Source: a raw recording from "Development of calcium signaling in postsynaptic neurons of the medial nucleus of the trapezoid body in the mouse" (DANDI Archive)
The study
The authors image calcium in neurons of the medial nucleus of the trapezoid body (MNTB), an auditory brainstem relay, in slices from mice aged one day to three weeks, spanning hearing onset (about day 12). Receptor agonists or trains of electrical stimuli are given.

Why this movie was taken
It is one recording of many, collected to compare calcium signalling through different transmitter receptors across ages. Here AMPA, agonist of AMPA-type glutamate receptors, is applied to a slice from a female mouse at postnatal day 21. Widefield fluorescence of GCaMP (brighter when calcium rises); genotype not given. Left: fluorescence, not corrected for bleaching. Right: dF/F against the first 40 s, roughly corrected for bleaching, from -13.7% (black) to +41.1% (white); dark grey is no change. Paired light and dark edges there suggest tissue movement, slowly darkening cells may be bleaching, and horizontal bands or uniform shifts may be optical. No motion correction. 100 frames, every second raw frame, about 6 s apart, 0 to 594.8 s; pixels binned 4x4. Dose and application time are not stored; scale not recorded. The recording was not chosen for what it shows and may be uneventful.

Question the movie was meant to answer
Does GCaMP fluorescence in MNTB cells change during a recording with AMPA application at this age, and if so when, where and by how much?

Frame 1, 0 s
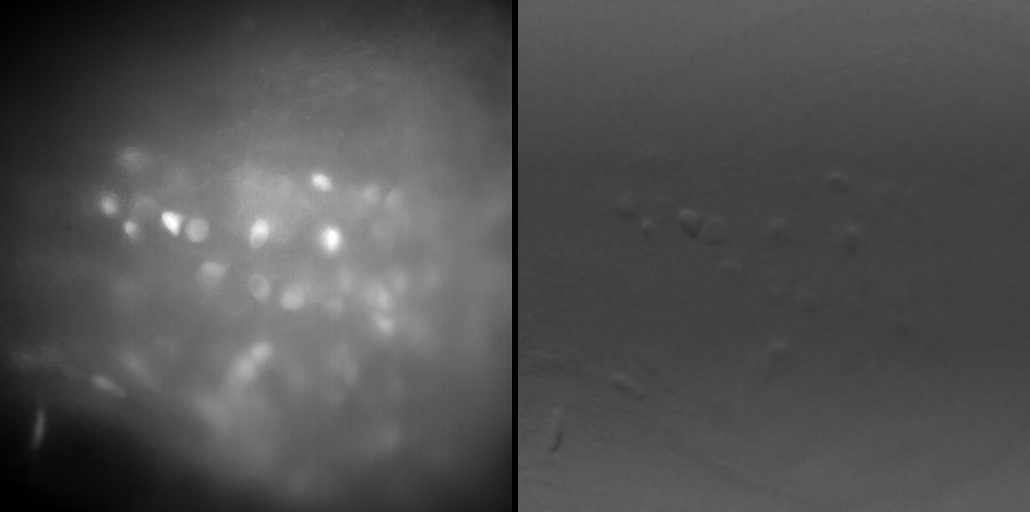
The principal neurons of the MNTB sit at rest in this slice, before any agonist effect can be seen. About twenty rounded somata stand out by GCaMP fluorescence, some sharp and others blurred because they lie deeper. Their unequal brightness could reflect resting calcium, indicator expression or depth; the brightest may be overloaded or damaged, but one frame cannot tell. The slender profiles near the tissue margin are probably not principal cell bodies, perhaps glia or vessel-associated cells.

In the intact brainstem, each principal neuron is typically driven by one giant glutamatergic terminal, the calyx of Held, and sends precisely timed glycinergic inhibition to other auditory nuclei. Fast AMPA receptors carry most of that drive by P21, after hearing onset. Applied AMPA bypasses the calyx and tests the receptors directly: cation entry depolarises the cell, and calcium may enter through voltage-gated channels or through AMPA receptors lacking edited GluA2. Strong potassium conductances, buffering and extrusion should limit the rise in mature neurons.

For now, dF/F is nearly flat across the somata. Their faint paired light and dark rims indicate slight tissue displacement, and the broad shading ignores cell boundaries, so neither reports calcium signalling.

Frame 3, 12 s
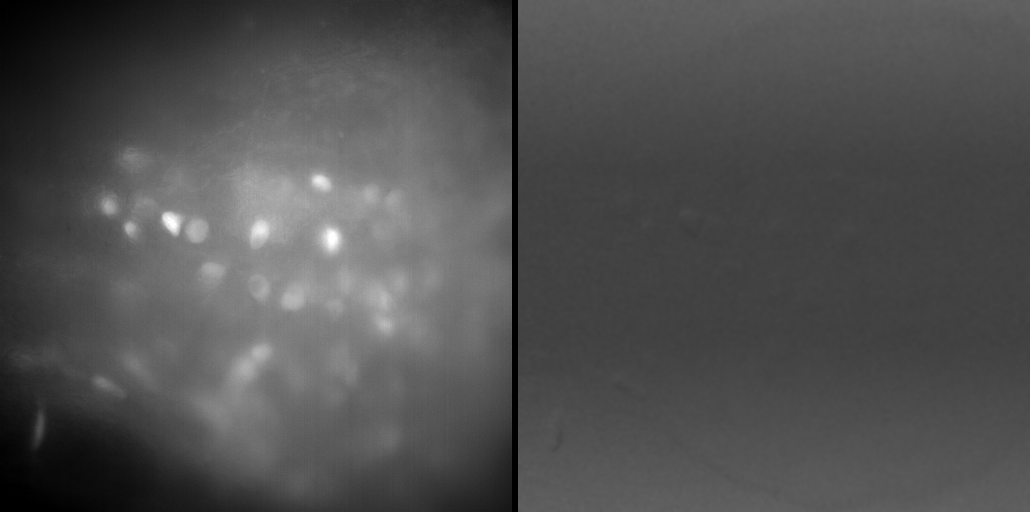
The principal neurons hold their calcium steady over these 12 s: no soma brightens or dims on its own, and the bright and faint cells keep their ranking. The paired rims in dF/F weaken because the slice is drifting slowly toward its margin and now lies nearer the average position of the baseline, which supports displacement rather than signalling. These frames belong to the 40 s reference, so a small, sustained difference between cells would be hidden, but a large, brief transient lasting several seconds should still show.

At rest, strong potassium conductances probably keep these neurons below spike threshold, with pumps and exchangers balancing calcium leak. Single spikes could still escape this slow sampling.

One moderately bright soma has a dimmer centre, consistent with GCaMP kept out of the nucleus, as in many healthy expressing neurons. Several of the brightest look filled throughout, which could mean indicator in the nucleus or simply out-of-focus light, so their health remains uncertain.

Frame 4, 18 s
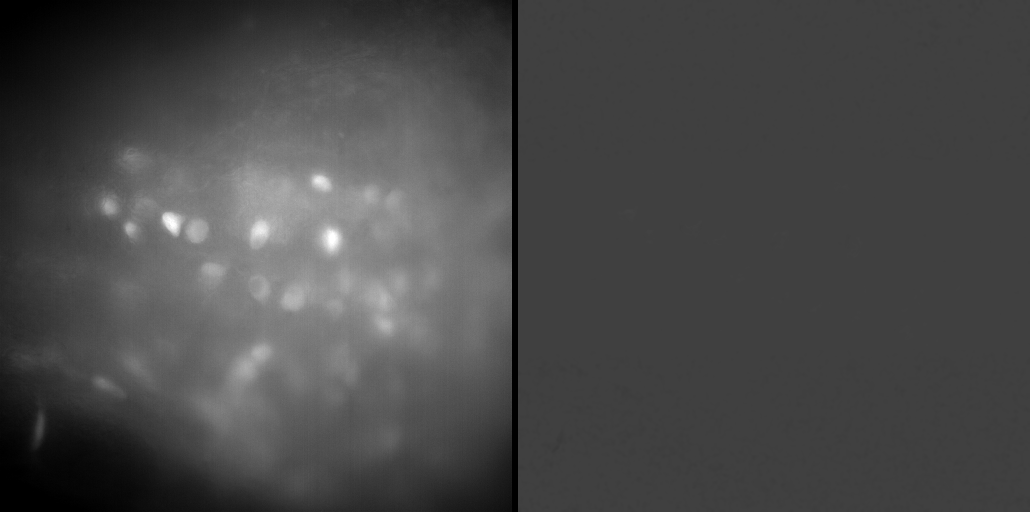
The principal neurons still show no calcium response: every soma keeps its brightness and rank against its neighbours, and dF/F is now almost featureless across cells and neuropil alike. The broad shading seen at 12 s has vanished within 6 s without any soma, cluster or tissue edge changing with it. This supports the earlier reading that the shading was optical rather than a shared calcium shift.

The near-perfect flatness should not be taken as unusually quiet physiology, because this frame lies inside the 40 s reference and sits close to its typical value. Nor does it mean that the slice is still: the somata have kept moving toward the margin at a steady, slow pace, and they are now passing through their average baseline position, where the rims cancel. Either AMPA has not yet reached these cells, or any depolarisation is too small to raise somatic calcium detectably; the missing application time leaves both open.

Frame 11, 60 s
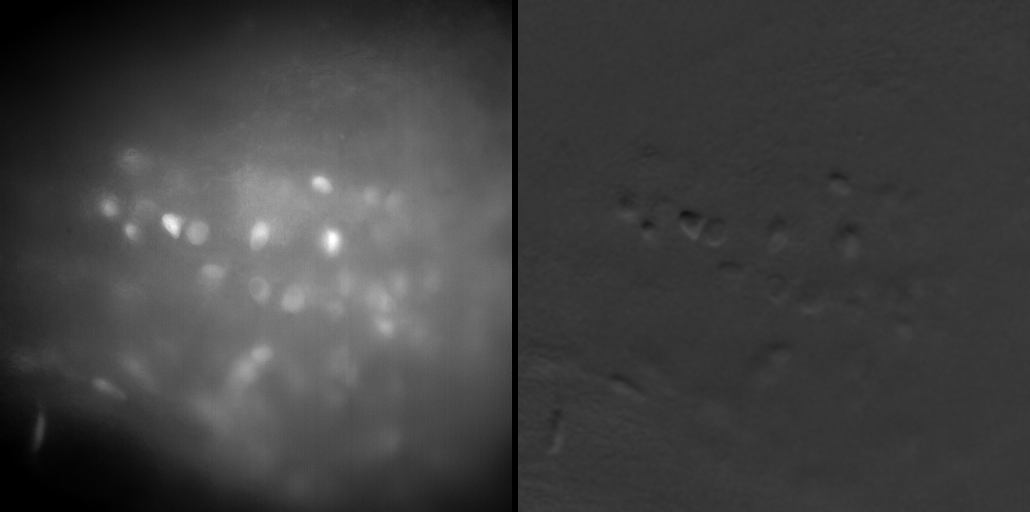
The principal neurons still give no convincing calcium response, even though dF/F is no longer flat. What has changed is their position: the slice keeps drifting toward its margin at a steady pace, by 60 s about a tenth of a soma diameter from where it started, so each soma gains a dark rim on one side and a light rim on the opposite side. The rims face the same way on bright and faint somata and on the slender marginal profiles, as expected if the whole field moves together. A calcium rise should instead fill a soma, and no cell does so; brightness ranking is unchanged.

Cell swelling from ion entry could also move tissue, but a shared direction fits slow slice drift better than local expansion. All of the tissue also dims smoothly, by about 4 to 5% in this first minute, with cells and the tissue between them alike. That fits bleaching better than a fall in calcium.

Small somatic rises could now be hidden by the moving edges.

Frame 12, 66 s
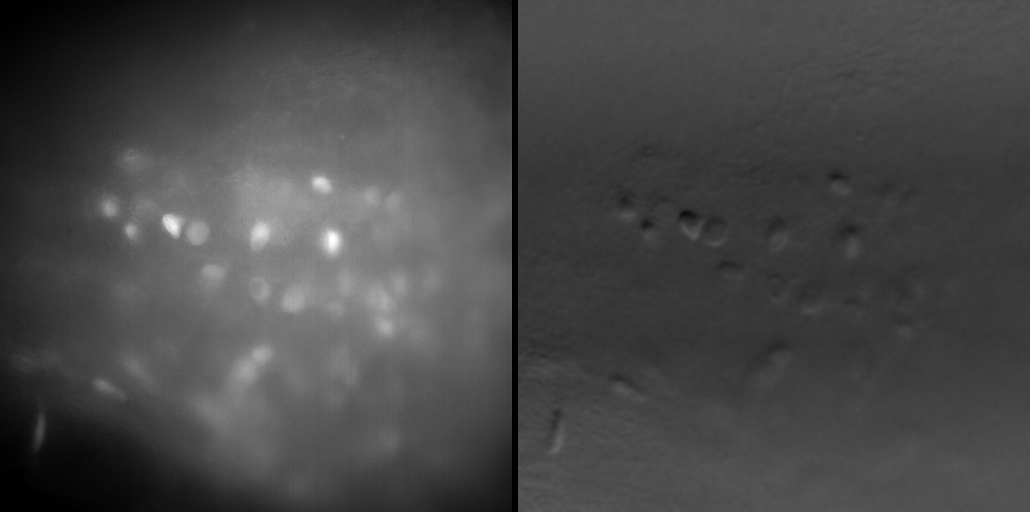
The principal neurons still show no calcium response at 66 s. No soma fills with signal, their brightness ranking holds, and the paired rims keep the same direction and nearly the same strength as at 60 s, so the slice remains displaced, with at most a little further drift.

What changes is a smooth lightening on either side of the soma band within 6 s, leaving the cells in a darker strip. Calcium in neuropil or glia could in principle rise around silent somata, but this shading runs in horizontal bands across the slice and into the nearly dark area beyond its margin, without following any cell or tissue boundary. It is therefore probably optical, like the shading that vanished by 18 s. Within the soma band, brightness stays on its slow downward course, so the gradual dimming there is still best read as bleaching.

Either AMPA has not yet acted, or its effect on somatic calcium is too small to separate from movement and shading.

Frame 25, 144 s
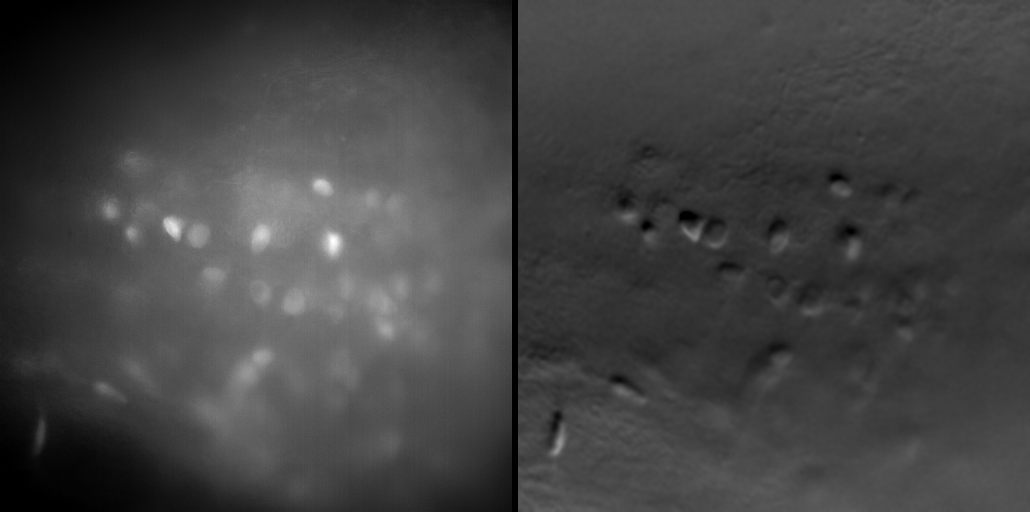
The principal neurons show no identifiable calcium response through 144 s, while the slice carries them further from their baseline position. Each soma, bright or faint, keeps its shape and rank, and none fills with a dF/F rise. Instead the paired rims strengthen gradually, again with the light side toward the slice margin, and the somata themselves shift slightly that way. The slender marginal profiles and the fine neuropil texture gain the same relief, and spacing between somata looks unchanged, so the tissue is moving together rather than swelling locally. Light crescents on the brightest cells are therefore displaced edges, not calcium entering one side of a neuron.

If AMPA is already present, receptor desensitisation may be limiting the response: AMPA, unlike kainate, strongly desensitises its receptors, and slow bath arrival would favour this. Mature potassium conductances could then hold depolarisation below the level that opens many calcium channels. Late arrival remains equally possible, and the growing edges could mask small rises.

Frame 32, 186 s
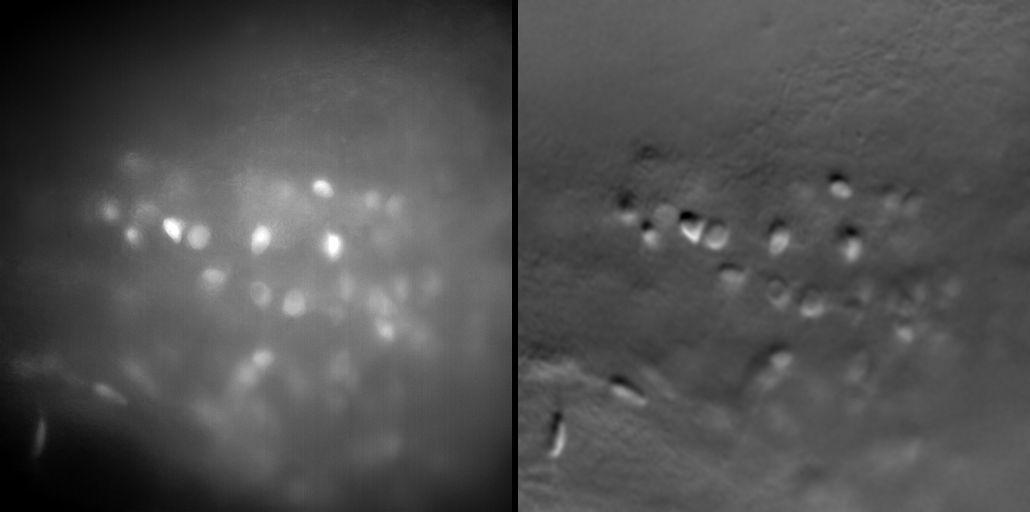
Calcium rises in most principal neurons between 174 and 186 s, the first response of the recording. Two bright somata lead: one on the side of the nucleus away from the margin and one beside the faint soma are already brighter at 174 s. Most others follow at 180 s, and several blurred, probably deeper cells only at 186 s. Followed as they move, responding somata gain typically about 50% in brightness over their surroundings by 186 s. Drift continues at its earlier pace and cannot produce this. The tissue between somata starts to brighten too, about 4% by 186 s, from neuropil, deeper cells or scattered light. One slender marginal profile also brightens slightly, so the response may not be confined to principal neurons.

The stagger of a few seconds fits AMPA soaking into the slice. The dataset's other AMPA recordings first brighten at about 145 to 170 s, and an NMDA recording from this animal shows no such rise, which favours recent AMPA arrival over earlier desensitisation. Calcium probably enters through voltage-gated channels, and directly as well: AMPA receptors at this synapse are reported to be calcium-permeable, with GluA1 giving way to GluA4 and very little GluA2 (PMC6961283).

A few somata do not respond, including two near the nucleus's edge. Weak receptor drive, poor health or poor indicator signal could explain them.

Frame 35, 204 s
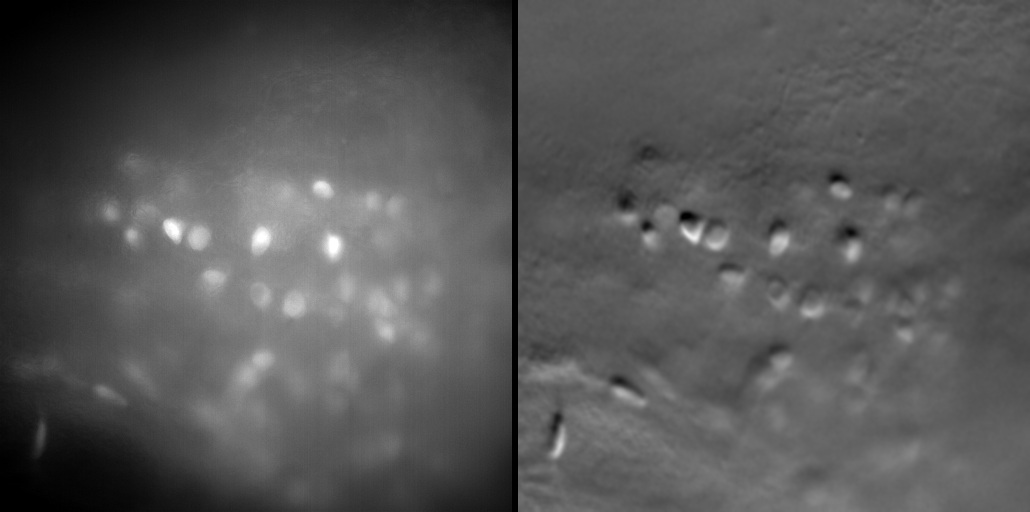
The responding principal neurons now split into different calcium time courses rather than sharing one plateau. Some of the earliest responders are already recovering: the bright soma that led on the side away from the margin and the small soma beside the faint one have lost roughly half of their rise by 204 s, as surface cells exposed first to AMPA might. Many others, including the evenly filled faint soma, hold their level, and a few blurred cells of the far cluster are still climbing. The slice goes on drifting, slightly faster than before, but movement shared by all cells would not lower some and raise others.

Fast recovery while neighbours stay high suggests that calcium entry is falling in those cells, through receptor desensitisation, calcium-channel inactivation or strong extrusion. In the sustained cells, a small non-desensitising receptor current may keep entry matched to clearance. Slow clearance from buffers or a later drug arrival could also prolong the signal.

The tissue between somata lags behind and reaches about 8% above its earlier level, more around the nucleus than in the tissue farthest from the margin. This lag argues against pure scatter from the sharp somata; neuropil and deep cells probably contribute. The edge somata that failed to brighten still do not respond, so a delay of a few seconds is unlikely.

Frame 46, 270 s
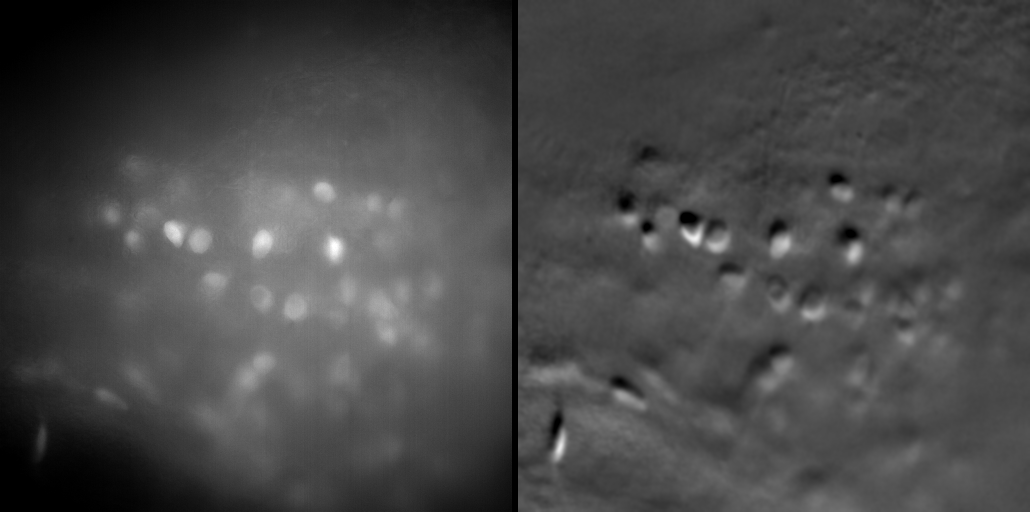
The responding principal neurons lower their calcium from 204 to 270 s, at very different speeds. Several early responders are back near their starting level, many crisp somata, including the evenly filled faint one, keep about half to two thirds of their rise, and most of the blurred somata of the far cluster still keep most of theirs. The tissue between cells loses more than half of its extra signal as well. No second rise appears.

Such a decline could mean that calcium entry is weakening, through receptor desensitisation, calcium-channel inactivation or AMPA washing out, while pumps and exchangers keep extruding calcium. In other work, the calcium pump PMCA2 is present in MNTB somata and proposed to clear calcium there (PMC5304411). The slower cells may be deeper, where drug leaves late, or may extrude less. Bleaching and focus change contribute: cells that never responded also lose some contrast, so I would not derive an exact decay rate.

The slice has drifted further toward its margin, strengthening the rims on somata and slender marginal profiles alike. Followed through that movement, the dark soma at the nucleus's edge never brightens against its surroundings, so it remains a probable non-responder rather than only a displaced edge.

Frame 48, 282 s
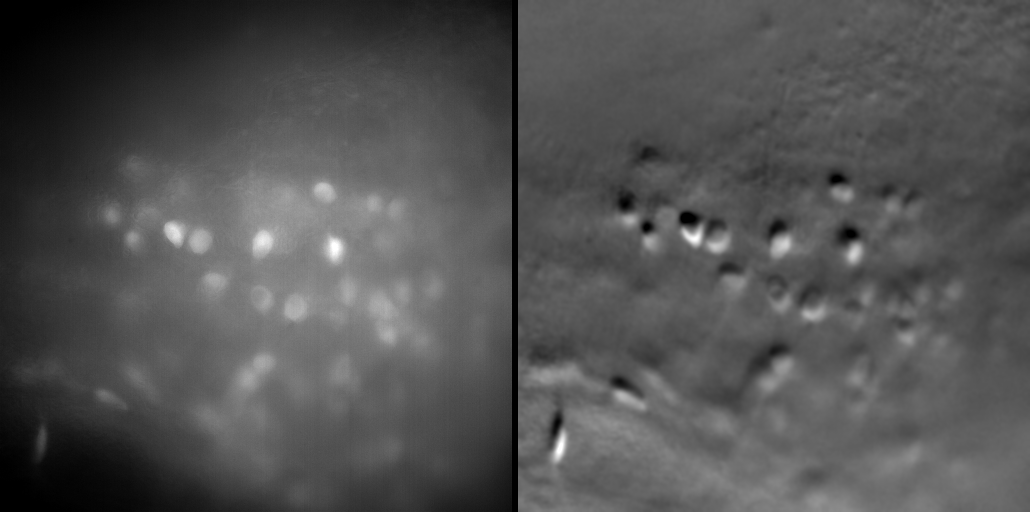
The responding principal neurons show no new calcium event between 270 and 282 s. The remaining elevations hold almost level over these 12 s: the evenly filled faint soma still keeps about half of its rise some 100 s after onset, while the earliest responders sit near their starting level. Slow extrusion could now be nearly balanced by a small residual entry, but the frames cannot tell this from lingering buffered calcium or a focus change.

The slice keeps drifting toward its margin at an unchanged pace, too little in 12 s to alter the paired rims much. The soma with the dim centre shows a dark ring around a greyer core, probably because its GCaMP-filled cytoplasm has shifted around an indicator-poor nucleus, rather than because calcium differs between compartments. Lightening at 282 s spans tissue and empty margin alike, so it is probably optical and not a neuropil or glial response.

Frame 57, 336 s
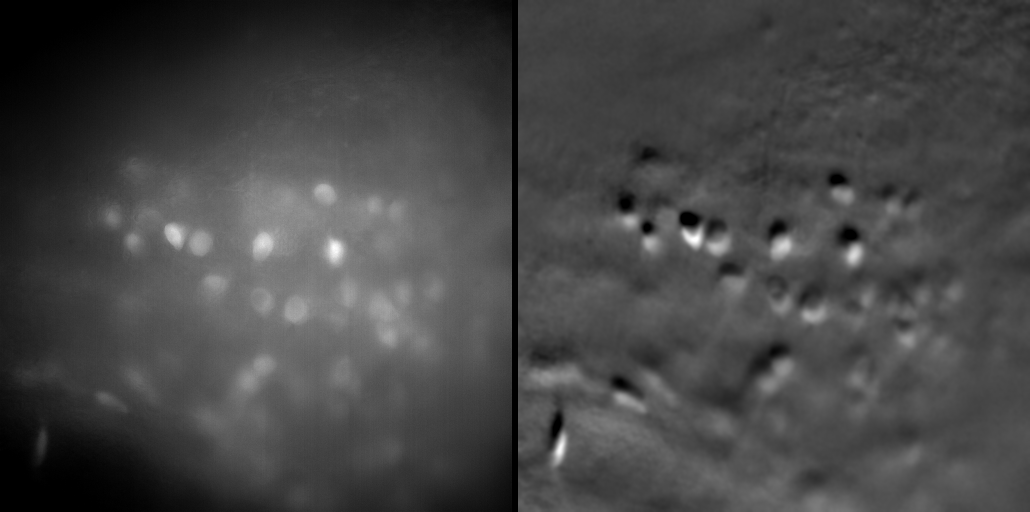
The responding principal neurons continue their slow calcium decline from 282 to 336 s, with no second rise. The evenly filled faint soma drops from about half to about a quarter of its peak rise. Its lighter look in dF/F overstates what is left, because the soma has moved off the place where its baseline was taken. Other crisp somata also fall, whereas several blurred somata of the far cluster keep most of their rise more than 150 s after onset. The tissue between cells returns to about its brightness just before the response.

The fall fits calcium entry that fades while pumps and exchangers catch up. The slow far cluster could hold AMPA longer, clear calcium more slowly or release it from mitochondria and buffers. Cells that never responded also dim somewhat against their surroundings, so loss of focus contributes to the apparent recovery, and neither complete return nor true persistence is secure.

The somata and slender marginal profiles shift slightly further toward the margin, deepening their rims together. The frame-wide darkening at 336 s also covers cell-poor tissue and the empty margin, so it is not by itself evidence of calcium recovery.

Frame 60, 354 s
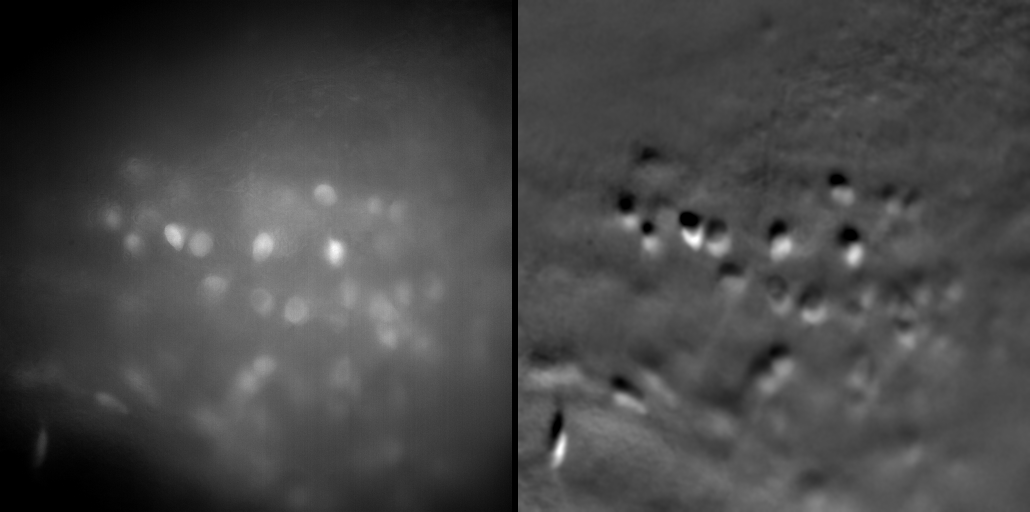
The responding principal neurons show no new calcium event from 336 to 354 s. Most somata ease down by a few per cent against their surroundings, including the evenly filled faint soma, which now retains only a small part of its rise nearly three minutes after onset. The blurred somata of the far cluster stay level and still above where they began. Over only 18 s, a slow extrusion tail and a near steady state with a little continuing AMPA-driven entry would look much the same, and slow defocus could produce the same small fall.

The slice continues to drift toward its margin at its usual pace, too slowly to change the paired rims much in this interval. A sizeable new rise filling a soma should have been detectable, which argues against renewed synchronous activation, though not against single spikes. A lightening near the margin at 342 s spreads across tissue and empty margin alike and reverses by 354 s, so it is probably optical rather than glial or neuropil calcium.

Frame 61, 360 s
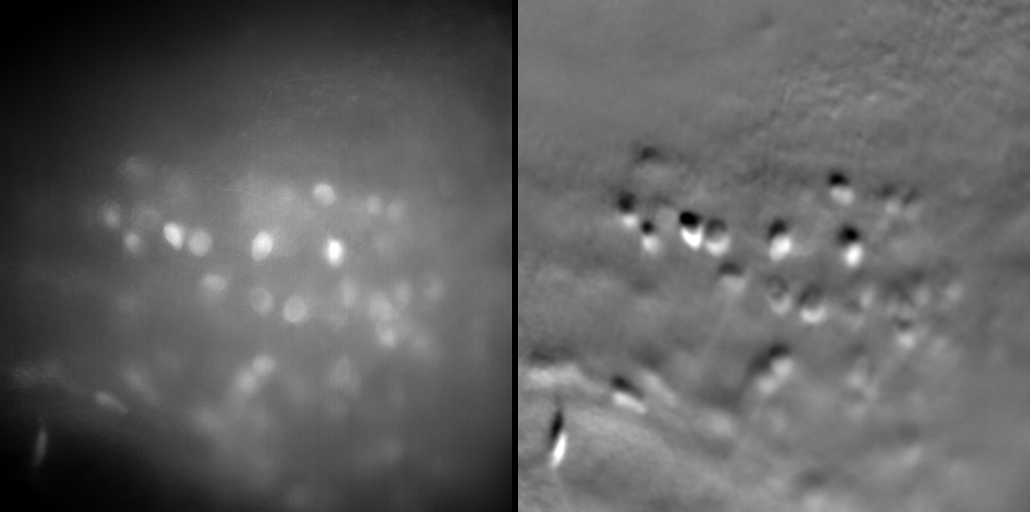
The principal neurons show no new calcium response between 354 and 360 s. Fluorescence jumps by about 7% across the slice in one 6 s step, but bright somata, faint somata and cell-poor tissue all lighten together, as does the nearly empty area beyond the margin. Somata gain in roughly the same proportion as the tissue around them, and the cells that ignored the rise at 174–186 s gain as much as the responders. A second AMPA response should again pick out the responding somata, so the step is probably optical or mechanical, although a small cellular contribution could hide beneath it.

The slice also moves at this moment: the somata jump back, away from the margin and sideways, about four times faster than the steady drift and against it. A disturbance of slice or bath that changed position, and perhaps focus, could account for both the movement and the brightening.

Just before the step, the faint soma beside the brightest cells had lost most of its rise, so slow extrusion, a small continuing AMPA current and full recovery all remain possible. From here on, absolute brightness cannot be compared with the earlier frames.

